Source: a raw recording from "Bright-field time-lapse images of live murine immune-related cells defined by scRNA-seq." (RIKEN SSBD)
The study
The depositors filmed single live mouse cells, then isolated each with an automated cell picker and assigned its type by single-cell RNA sequencing. One set covers three cell lines (T cell, leukemia, hematopoietic progenitor), imaged as a mixture (inferred from the file name); another covers primary CD4+ T, CD8+ T and B cells from blood.

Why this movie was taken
It is one recording of many in a collection pairing label-free movies with sequencing-defined cell types, and was not chosen for a particular event. The central cell was typed as the leukemia line; any other cell in view is of unknown type. Greyscale transmitted light, single focal plane, 20x objective; brightness is optical contrast and depends on focus, not a reporter. 30 frames, 1 min apart, 0 to 29 min. The field is 32 x 32 µm, enlarged 4x from 100 x 100 pixels (0.08 µm per pixel as shown), with fixed contrast. The crop appears to be re-centred on the cell (inferred), so travel across the dish cannot be read. No treatment is recorded; medium, temperature and substrate are unknown.

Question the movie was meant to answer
What do the shape, outline and internal texture of this cell look like over 29 min, and do they change?

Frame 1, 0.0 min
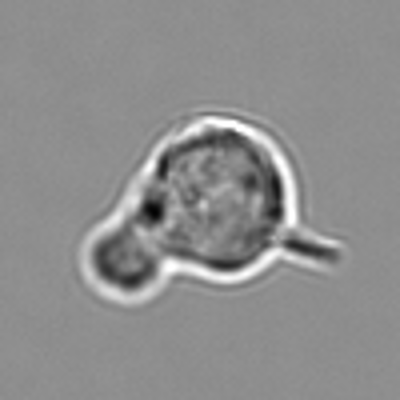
This is a single mouse leukemia-line cell, a blood-derived cell with a large nucleus, thin cytoplasm and a contractile actin–myosin cortex under the membrane. In leukocytes generally, cortical tension rounds the cell, while local actin polymerisation or weakening of the cortex lets pressure push out protrusions and blebs. With no label, contrast comes from refraction and focus, so the recording tests how far shape and internal texture alone reveal the cell's behaviour over 29 min, alongside its sequencing-defined identity.

At the start the cell is strongly asymmetric rather than resting as a sphere. The main body, roughly 10 µm across, probably holds the nucleus in its broad, finely mottled interior, although no nuclear envelope can be traced with confidence. On one side the body narrows into a rounded lobe about 5 µm wide; on nearly the opposite side it carries a thin, stiff-looking process about 4 µm long. A dense spot at the base of the lobe may be a vesicle, granule or membrane fold.

The lobe could be a large bleb, a leading protrusion or an attached small cell or fragment; the process could be a trailing tail, a retraction fibre or a filopodium-like extension. The smooth, unbroken outline argues against lysis, but one frame cannot establish polarity or viability.

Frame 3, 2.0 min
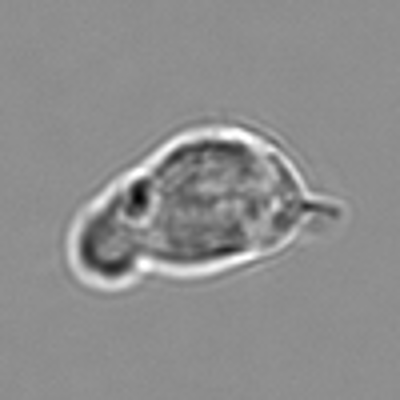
The cell is actively remodelling its cortex, changing from compact to elongated within a minute. By 1 min the main body is smoothly rounded with no visible process, and a short-lived streak about 3 µm long marks its interior near one flank, probably a surface fold or nuclear indentation. By 2 min the body has narrowed and tapers away from the lobe, ending in a thinner process about 3 µm long. Actomyosin contraction along the flanks, pushing cytoplasm toward both ends, could explain this, as could tension from an adhesion at the tapered tip. A paler zone now separates the mottled interior, probably nucleus, from that tip.

The process may have retracted and re-formed, or swung out of the focal plane, so it need not be one continuous structure. The lobe keeps its size throughout, whereas blebs in other cells expand within about 30 s and retract over one to two minutes (PMC4632591). Its neck looks broader now, favouring a stable extension of this cell, although an attached fragment remains possible. At 1 min the dense spot stands 2–3 µm inside the cell edge with a partial pale rim, and by 2 min it is an oval about 2 µm long at the lobe's base. Cytoplasm all round it at 1 min favours an internal vesicle or granule over a membrane fold.

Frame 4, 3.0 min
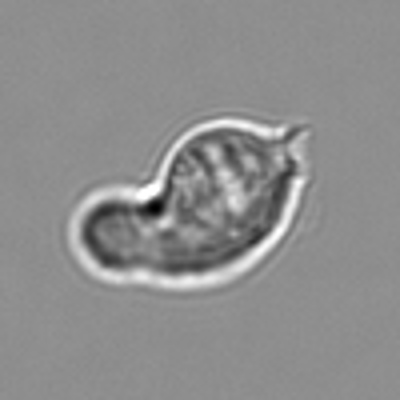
The cell is probably pushing cytoplasm into the lobe while its cortex bends and wrinkles around the main body. The lobe is now a broad, blunt cylinder about 5–6 µm wide, and its interior runs into the body along the outer flank, where the former constriction is only a shallow dent. This makes an attached fragment unlikely and favours a sustained protrusion, driven by actin growth, internal pressure or both.

The opposite flank folds into a sharp notch. The dense spot now sits in that corner, where refraction at the fold may darken it, but it was well inside the cytoplasm at 1 min, so an internal vesicle or granule carried against the cortex remains the better reading. New oblique bands cross the body, probably surface wrinkles or a creased nucleus under uneven contraction.

At the far end, the single process has given way to a blunt edge with short, ragged projections, possibly a retracting tail or ruffles. A lobe-first polarity is plausible, but re-centring hides travel and cell rotation could contribute to the change.

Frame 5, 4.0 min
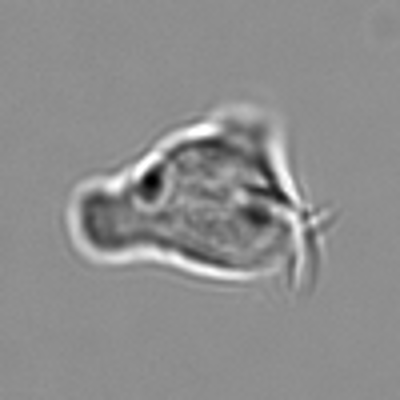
The cell keeps its lobe but rapidly reorganises its opposite end, where the blunt, ragged edge has spread into thin, curved folds and short crossing spikes, beside a blurred bulge about 5 µm wide that probably rises out of focus. Actin-driven membrane ruffling would fit this speed, but a wrinkled, retracting rear or a tilting cell could look similar.

The lobe is slightly narrower, about 4–5 µm, so the inflow of cytoplasm I suggested has not visibly continued. The sharp notch has opened into a shallow slope, yet the dense spot persists as an oval roughly 2 µm long with a pale rim. It therefore does not depend on the notch, which supports an internal granule, vacuole or large vesicle; a deep membrane pocket, perhaps closing into a macropinosome, remains possible. A second dark patch lies near the ruffled end.

The oblique bands have vanished, leaving fine mottling, which favours transient surface wrinkles or nuclear creases. Front and rear remain unresolved.

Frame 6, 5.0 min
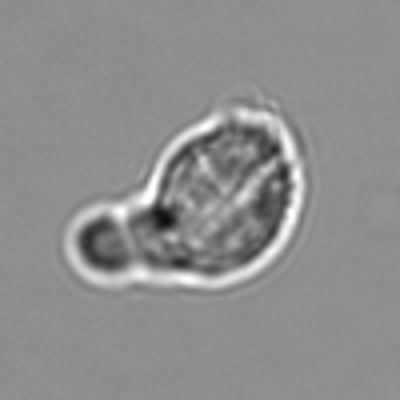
The cell has drawn its ruffled end back into a smooth oval body about 11 µm wide and 13–14 µm long, while the lobe has become two-part. The folds and crossing spikes are gone within a minute, leaving only faint wisps at one edge, although the cell is still about 19 µm from end to end. The change is therefore mainly at the margin. Actin disassembly plus cortical tension would explain it, although tilt may contribute.

The lobe now has a smooth, round cap about 5 µm wide, set off by a slight waist and a fine line from a granular neck about 3 µm long. Because the cap is about as wide as the lobe was before, it is probably the same lobe, with cytoplasm drawn into a neck behind it. A new bleb with old cortex across its base, a contractile ring, or overlap of two surfaces is also possible.

The dense spot has lost its clear rim and again sits near the neck–body corner; viewing angle or focus could hide the rim, so this does not change its likely internal position. Long creases have returned in a V across the body, probably surface folds or nuclear clefts.

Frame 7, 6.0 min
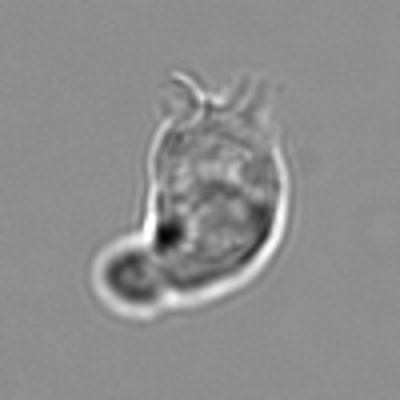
The cell has started a second burst of membrane activity at the end opposite the lobe, where curved sheets or folds about 3 µm tall stand up from a faint, probably thinner edge. Their withdrawal at 5 min and return within a minute favour repeated actin-driven ruffling over one collapsing tail, although rocking of the cell could bring them in and out of focus.

The granular neck has been absorbed into the body, so the smooth cap, still about 5 µm wide, now sits directly against it. The dividing line has faded, giving no support to a ring closing toward separation. A lasting knob opposite a ruffling edge resembles a leukocyte uropod, so my lobe-first polarity now looks less likely than ruffles in front, though travel remains hidden.

The V-shaped creases have gone as the body lengthened, consistent with surface folds being pulled out. A rounded domain near the lobe may be the nucleus. The dense spot persists in the corner, still unidentified.

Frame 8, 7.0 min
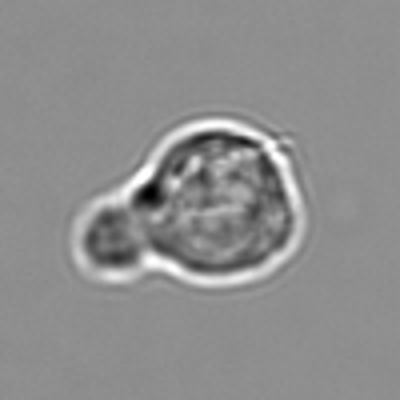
The cell has ended its second ruffling burst and pulled itself back into a compact body about 11–12 µm across. The membrane sheets opposite the lobe are gone within a minute, leaving a spike of 1–2 µm on an otherwise smooth edge. Ruffled at 4 and 6 min and smooth at 5 and 7 min, the cell may be alternating actin-driven protrusion with withdrawal, though two rounds at one-minute sampling cannot establish a rhythm, and tilt may add to it. Lobe and body together stay about 18–19 µm long throughout, so these rounds have mainly rebuilt the margin rather than stretched the whole cell.

A thin crease again crosses the body as it rounds, consistent with slack surface or the nucleus folding under compression. The lobe survives at about 5 µm, now more mottled inside, so it is not following the ruffles' cycle; that suits a lasting uropod-like knob, still unproven.

The notch beside the dense spot has opened into a nearly straight flank, yet the spot stays strong just inside it. This again favours an internal body, perhaps a vacuole or granule.

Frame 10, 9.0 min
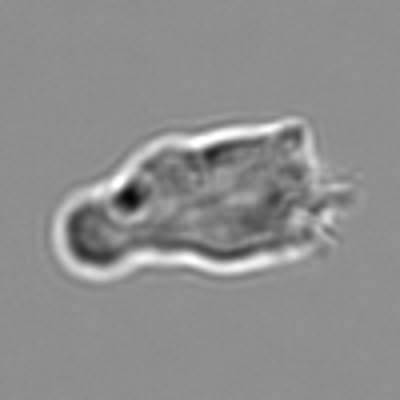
The cell has swung from its tightest contraction yet to its longest extension so far. At 8 min it is only about 16 µm from end to end, its outline covers about a fifth less area than a minute before, and the main body is a sphere about 9–10 µm across with small membrane tufts at its edge. Cortical actomyosin tension probably drew it in, making it taller and folding surplus membrane. A closed contour about 9 µm wide surrounds coarse patches and runs across the lobe junction; it may be the nucleus filling the contracted body, or the raised body overlapping the lobe. One minute later the cell is about 20–22 µm long, with a blunt, angular end and crossing spikes 2–3 µm long, consistent with renewed actin-driven ruffling, though tilt may contribute. The patches have already given way to fine, lengthwise texture, arguing against lasting chromatin condensation.

Protrusion at 4, 6 and now 9 min recurs at the same end but unevenly, so an irregular extension–contraction cycle fits better than a steady rhythm. The lobe persists opposite, its cytoplasm continuous with the body, still compatible with a uropod. At 8 min the dense spot merges with the dark band between that contour and the lobe, so its crescent shape may be overlap rather than squeezing; at 9 min it is again a rounded, pale-rimmed body about 2 µm across.

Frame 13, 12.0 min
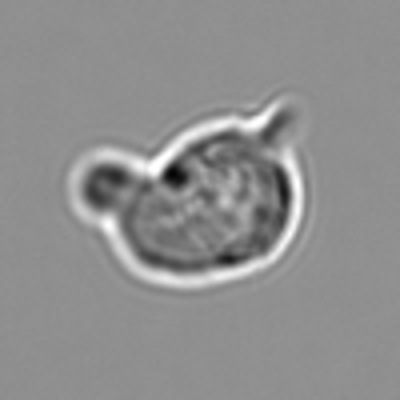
The cell contracts again, then shifts its bulk from side to side around a persistent lobe. Within a minute of its longest extension so far, the main body rounds to about 11 µm and the blunt, spiky end collapses to a tapering process about 6 µm long, consistent with renewed cortical tension and loss of protrusive actin. At 11 min a faint arc extends several micrometres beyond this end, possibly a thin lamella or an out-of-focus fold. By 12 min only a rod about 3 µm long remains.

The body bulges on the dense spot's flank at 11 min and on the opposite flank at 12 min, suggesting uneven cortical contraction or rolling. The neck, distinct at 10 min, broadens and then disappears into the body, leaving the lobe sharply constricted but attached; this looks like shape change rather than progressive pinching off.

At 10 min the spot touches the dark band just inside the cell edge but shows no opening to the outside, and its inner end keeps a pale rim, so an inclusion lying against the cortex fits at least as well as a membrane pocket. It stays at the lobe–body junction throughout.

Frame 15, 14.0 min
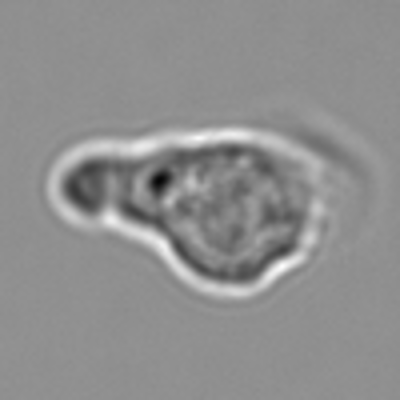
The cell re-extends opposite the lobe, this time by inflating before it spreads. By 13 min a smooth, rounded bulge about 4–5 µm wide has emerged beside the shortened rod, with a tiny bud farther along the edge. Cytoplasm pushed through a weakened cortex could do this, as could a broad actin-driven protrusion. By 14 min the bulge has given way to a poorly defined margin with a faint arc several micrometres beyond it, probably a thin lamella or raised fold; a slight loss of focus across the cell may also blur this edge. Repeated protrusion here supports ruffles in front and the lobe as a uropod-like rear, though travel remains hidden.

The neck, still pinched at 13 min, has broadened by 14 min into a smooth taper, so the lobe is not separating. The dense spot has left the corner and now lies inside a pale-rimmed area of the neck, about 3 µm from the edge. This again favours an internal vacuole or inclusion, although a pocket seen from above could look similar.

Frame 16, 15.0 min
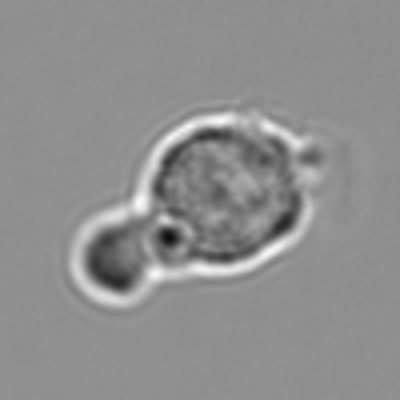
The cell's cortex tightens again and rounds the main body to about 11–12 µm, while the neck that tapered smoothly at 14 min pinches into a sharp junction. The cell is still roughly 20 µm from end to end, so cytoplasm has probably been redistributed out of the neck rather than the whole cell shortening. The lobe widens slightly, to about 5–6 µm, so some of that cytoplasm may have entered it as well as the body. The lobe also swings round the body by roughly 40°, through bending at the neck or rotation of the cell.

Opposite the lobe, the poorly defined margin has mostly closed into a firm edge. A knob of 2–3 µm and a very faint arc remain, probably a remnant of the protrusion or a new small bleb.

The dense spot is now round, 1.5–2 µm wide, inside a nearly complete pale ring about 3–4 µm across at the junction. A vacuole holding dense material would look like this, but the cell still looks slightly out of focus, and a single refractile granule could then produce such a ring optically.

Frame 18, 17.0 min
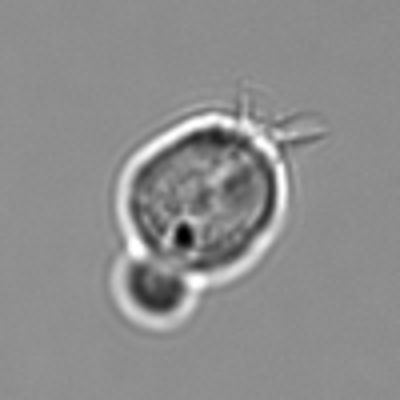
The cell runs through another spread-and-contract cycle, and this time protrusion is not confined to the end opposite the lobe. At 16 min the main body fans into a wedge with a ragged far edge, while a thin-edged bulge about 4 µm across appears on the flank beside the lobe, either a bleb or an actin-driven fold. By 17 min cortical tension has probably drawn both in, leaving a smooth oval body about 11 by 13 µm. Spikes and a leaf-like fold 3–4 µm long remain opposite the lobe, probably membrane being withdrawn or newly extended. A single fixed front is therefore less certain than I suggested.

The lobe becomes a compact knob about 4–5 µm wide as the neck is absorbed into the body, but it stays attached. It keeps swinging the same way as before, by about 30° in these two minutes, with the ruffled end opposite it; the whole axis is turning, by active re-orientation or passive rotation.

The dense spot now lies well inside the body, nearly 4 µm from the edge, weakening the edge-pocket idea. Its pale surround looks angular at 16 min and tighter by 17 min, but the cell also comes into sharper focus, so the rim cannot show whether the structure deforms.

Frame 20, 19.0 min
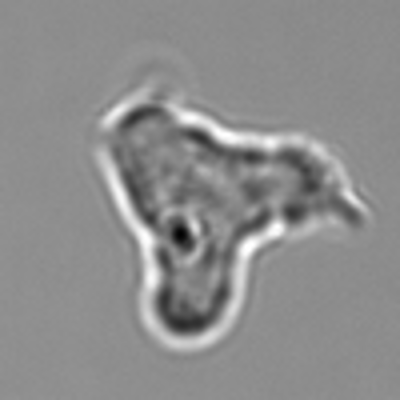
The cell is breaking out of its rounded state into competing protrusions. By 18 min the body has lengthened to about 15 µm, with an uneven outline, and the spikes and leaf-like fold have given way to a small bud about 2 µm across. The lobe–body axis has now turned roughly 80° since 14 min. By 19 min the cell has three arms: the lobe, a blunt end with a faint arc beyond it, and a new side arm roughly 6 µm wide and up to 10 µm long, tipped by a short process. Its outline covers about a fifth more area than a minute before, so it has probably flattened as it spread. Two actin-driven fronts competing for cytoplasm could produce this, as could pressure pushing through weak cortex. It further weakens the idea of a single fixed front.

The line across the lobe's base at 18 min disappears by 19 min as the lobe widens to about 6 µm and its interior joins the body. This argues against a closing septum and makes the lobe more changeable than a fixed uropod knob.

The dense spot stays near the lobe's base inside an oval pale ring, well clear of the edge, still favouring an internal vacuole or inclusion.

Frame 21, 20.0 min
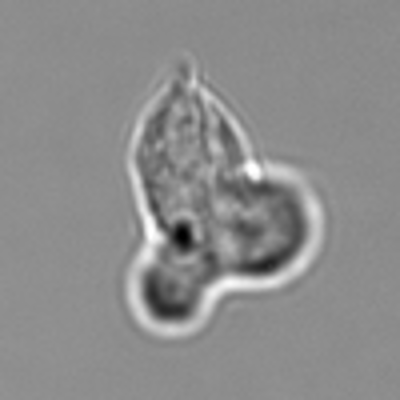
The cell resolves its three-armed shape by rounding up the side arm while drawing the end opposite the lobe into a point. Within a minute the arm loses its tip process and becomes a smooth, broad bulge about 8 µm across, probably as cortical tension and cytoplasmic pressure replace directed extension; rolling could contribute. So the arm did not take over as a stable front, as I had considered possible at 19 min.

The tapered part has thin edges, fine texture and lengthwise lines converging on a small spike, suggesting a flatter region stretched toward an attachment or folded during retraction. The bulge has a stronger rim and coarser patches, so it is probably thicker; the nucleus may have shifted into it, though no envelope is visible. A very bright point where the two meet is probably a sharp membrane fold.

The lobe narrows again to about 4–5 µm but stays attached. The dense spot remains beside its neck, with a fainter, incomplete pale rim, leaving its identity unresolved.

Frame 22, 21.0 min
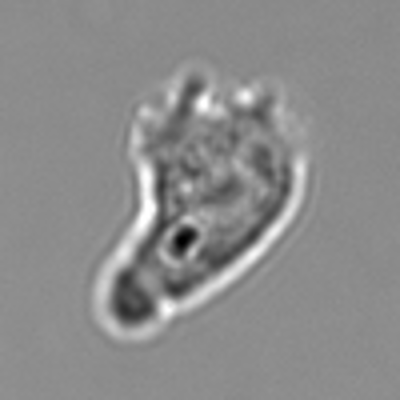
The cell has merged its competing arms into one broad front opposite the lobe, taking a fan shape about 20 µm long. The side bulge has flattened into a smooth, convex flank within a minute, probably as its cytoplasm flowed back into the body under cortical tension, although rolling could also hide it. The pointed end has been replaced by a ragged margin more than 10 µm wide, with several short projections up to about 3 µm long. Actin-driven ruffles or spikes would fit, and so would membrane folding during retraction.

This return to a lobe at one end and ruffles at the other revives the uropod-like rear as a recurring arrangement, though not a fixed one. The lobe, about 4–5 µm wide, now bends off a tapering neck, with a sharp crease on one side but no complete constriction.

The dense spot is an oblong about 2 by 1.3 µm well inside the cell, with a nearly closed, box-like pale rim that follows its outline. A vacuole with dense contents or a solid refractile inclusion could both look like this. The bulge's coarse patches no longer form a separate domain, so my suggestion that the nucleus had moved there gains no support.

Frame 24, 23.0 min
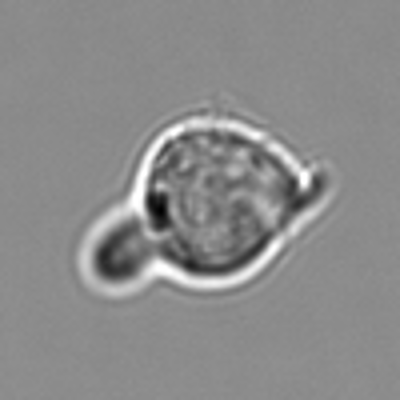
The cell gathers its broad ruffled front into one narrow tuft and then contracts again. By 22 min most of the ragged margin has closed into a smooth flank, leaving a dense rod about 4 µm long among fine folds. A granular neck about 5 µm long now separates body and lobe at the other end, so the cell reaches its longest yet, about 24 µm, even as its front closes. By 23 min only a pointed process of 2–3 µm remains on a body rounded to about 12 µm. Loss of protrusive actin plus cortical tension would explain this, though rolling may contribute to the end's swing around the body.

The neck is absorbed within the same minute while the lobe persists, so this resembles reversible flow of cytoplasm rather than pinching off. The lobe also swings back by about 25°, beginning to undo its earlier turn.

As the body rounds, the dense spot changes from an oval in a pale ring to a blunt strip about 3 by 1.5 µm against the cortex. Curved contours beside it may mark the nucleus pressing it outward. A deformable vacuole would fit, but so would a compact rod or plate turned side-on, since its width stays near 1.5 µm.

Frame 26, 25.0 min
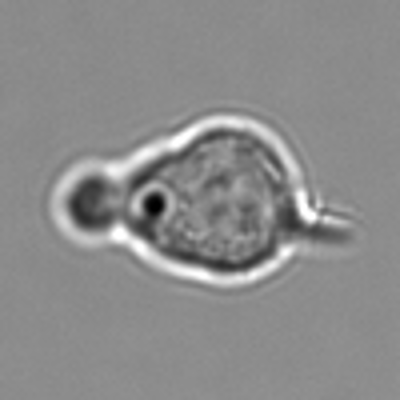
The cell runs another quick ruffle-and-gather cycle opposite the lobe. By 24 min the pointed process has given way to a ragged margin about 12 µm wide with folds 2–4 µm tall, fitting a burst of actin-driven ruffling. A minute later that margin is smooth and only a straight process 4–5 µm long remains. The 21–22 min sequence was similar, so gathering of surplus membrane into a retracting tuft is plausible, though a fold turned edge-on could look the same.

At the other end, the body that met the lobe abruptly at 24 min stretches into a cone by 25 min, leaving the lobe as a round, attached cap. Cytoplasm probably moved back into the neck. The lobe has also swung a further 30° or so, back to about where it lay at 14 min.

The dense spot changes from a cortical strip to a blunt, rimmed rod nearly 3 µm long and little more than 1 µm wide, then to a 2 µm disc. The rod keeps its form after leaving the cortex, so a rigid rod or plate rotating end-on fits better than a vacuole being squeezed, though focus leaves room for either. A second rounded patch at 24 min, possibly a nucleolus or vacuole, is no longer distinct.

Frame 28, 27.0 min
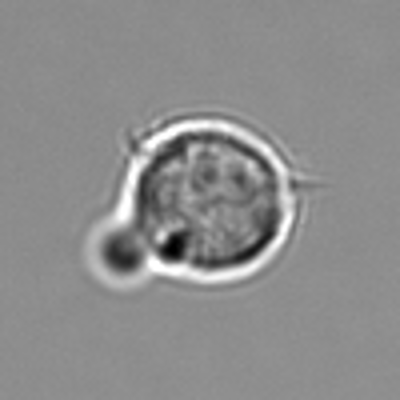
The cell first stretches its lobe end, then pulls that cytoplasm back into the body. At 26 min a neck about 4–5 µm long, with a rounded shoulder, joins the lobe to a smoothly rounded body. Opposite, the straight process has gone, and a faint arc about 5 µm beyond the edge suggests a thin lamella or an out-of-focus fold. By 27 min the neck is absorbed and the body is 11–12 µm across, probably under cortical tension. A fine spike about 3 µm long and a tuft on the lobe-side flank may be surplus membrane.

The lobe now meets the body abruptly. It looks smaller, about 4 µm, but its softer edge suggests tilt out of focus, and past necks reversed, so severing is not shown.

The dense spot moves into the neck and then returns with the cytoplasm to the corner. Its ring becomes one-sided, so an internal inclusion still fits, with its nature unresolved. Two dark patches in the rounded body could be nucleoli or surface folds.

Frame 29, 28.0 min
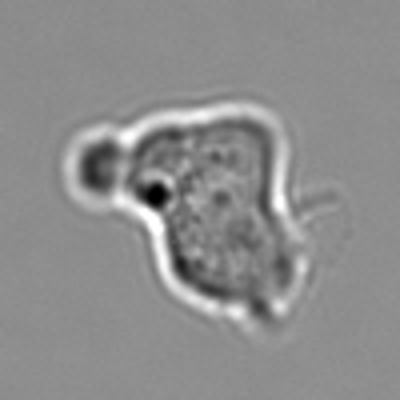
The cell breaks out of its rounded state again, stretching to about 20 µm and bending where the lobe end meets the body. Cytoplasm has probably flowed back toward the lobe as cortical tension eased unevenly, rebuilding a broad shoulder with a concave flank. The far end now carries a ragged margin and a small dark projection, with thin spikes or a fold about 3 µm long on the adjacent flank. This fits renewed actin-driven protrusion, though rolling may contribute.

The lobe is again about 4–5 µm wide, but its edge stays softer than the body's, so it is probably still tilted out of the focal plane and its smaller look at 27 min need not be lost volume. A pale line crosses its base, but similar lines have faded before.

Fine granules now lie on the lobe side of a smoother area containing small round spots, possibly cytoplasmic organelles behind a nucleus with nucleoli. That would suit a uropod-like rear, but no envelope is visible. The dense spot is again a compact disc about 2 µm wide with a partial pale rim, leaving vacuole and solid inclusion both possible.

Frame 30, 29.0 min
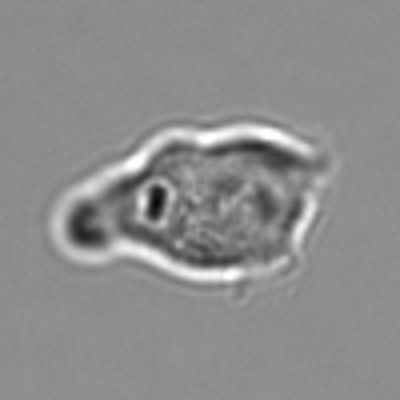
The cell ends the movie straightened along one axis, about 20–21 µm long. The bend and shoulder at the lobe end have smoothed into a cone, probably as uneven cortical tension evened out and cytoplasm filled the neck, although rolling could help. The lobe keeps its 4–5 µm width and opens into this cone, and the pale line across its base has gone, so again nothing shows it being cut off. The opposite end is angular, with one short pointed corner and faint tufts, consistent with continuing actin-driven remodelling.

The dense spot has changed from a disc to a straight-sided rod nearly 3 µm long, inside a closed pale rim in mid-neck. Keeping blunt ends here, away from the cortex, fits a rigid rod turning side-on better than a squeezed vacuole, though focus prevents certainty. The small round spots have given way to streaky texture, so my nucleus-and-nucleoli reading gains no support.

Over 29 min, the cell's outline changes repeatedly and reversibly, while the lobe and inclusion persist.

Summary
A blood-derived leukemia cell's shape probably reflects a balance between actin-driven protrusion, which spreads membrane, and tension in the actin–myosin cortex, which rounds the cell. The movie fits this, though neither protein was imaged. The cell repeatedly spread ragged folds and spikes opposite a rounded lobe (4, 6, 9, 16, 21, 24 and 28 min), and between these bursts drew back into a smoother body, most compact at 8 and 27 min (also 7, 10, 15, 17 and 23 min). The intervals were irregular, and most switches were complete between frames a minute apart. End-to-end length ranged from about 16 µm (8 min) to 24 µm (22 min). The lobe–body axis turned roughly 80° from 14 to 18 min, then mostly back by 25 min. At 19 min a side arm competed with the usual end, then merged into one broad front by 21 min. The lobe, usually 4–6 µm wide, persisted while its neck lengthened, pinched and refilled, most likely by reversible cytoplasmic flow. A dense inclusion stayed near the lobe's base. The cell ended elongated, about 20–21 µm long, with no visible lysis or division.

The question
The movie answers this partly. Shape and outline are clear: the cell is an asymmetric body with a persistent lobe, and its outline changes nearly every minute, from rounded (7, 15 min) to ruffled (6, 21 min) to elongated (9, 22, 29 min). The smooth lobe contrasts with the ragged opposite end. Texture is less certain. The interior is coarsest when the cell is compact (8, 17, 27 min) and finest when stretched or slightly out of focus (9, 14 min), so it follows shape and focus rather than changing lastingly. One dense inclusion stands out, best seen at 21, 24 and 29 min. A closed contour at 8 min may be the nucleus, but no envelope can be followed. Rolling and focus could alter both outline and texture, and travel is hidden. Three other leukemia-line cells in this collection also ruffle and change shape; a lasting knob opposite the ruffles is clear in one and appears late in another, while single cells of the T-cell and progenitor lines stay nearly round. That hints at a line-typical behaviour, but so few cells cannot establish it.

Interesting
1. The dense inclusion appears compact (25 min), oblong (21 min) and rod-like (24, 29 min), usually with a pale rim, and where it stands clear of the cell edge it is never more than about 3 µm long. A rigid rod or plate turning fits best, perhaps a crystal or ingested particle, though a vacuole is not excluded. I am fairly confident it is internal, but not of its nature. In motile dendritic cells lysosomes gather at the uropod (PMC8184920), so a lysosomal body at the lobe's base is one guess. Z-stacks, polarised light, membrane and lysosome dyes, or electron microscopy would separate these.

2. The lobe outlasts every ruffling burst, unlike typical blebs, which retract over one to two minutes (PMC4632591). It may be a uropod-like rear; I am moderately confident of a lasting polarity, weakly of a uropod. In T cells uropods concentrate CD44 and ERM proteins (PMC2808253), so labelling these and myosin would test its identity, and uncropped tracking would show whether it trails and whether the turn at 14–18 min was a change of course.

3. Ruffling and rounding alternate irregularly, mostly at one end, suggesting that protrusion and contraction inhibit each other, or that the cell lacks firm adhesion. I am confident of the shape changes but unsure of the cause. Faster 3D imaging of actin and myosin reporters, with Arp2/3 or ROCK inhibitors and adhesive versus non-adhesive substrates, would test this and exclude rolling.

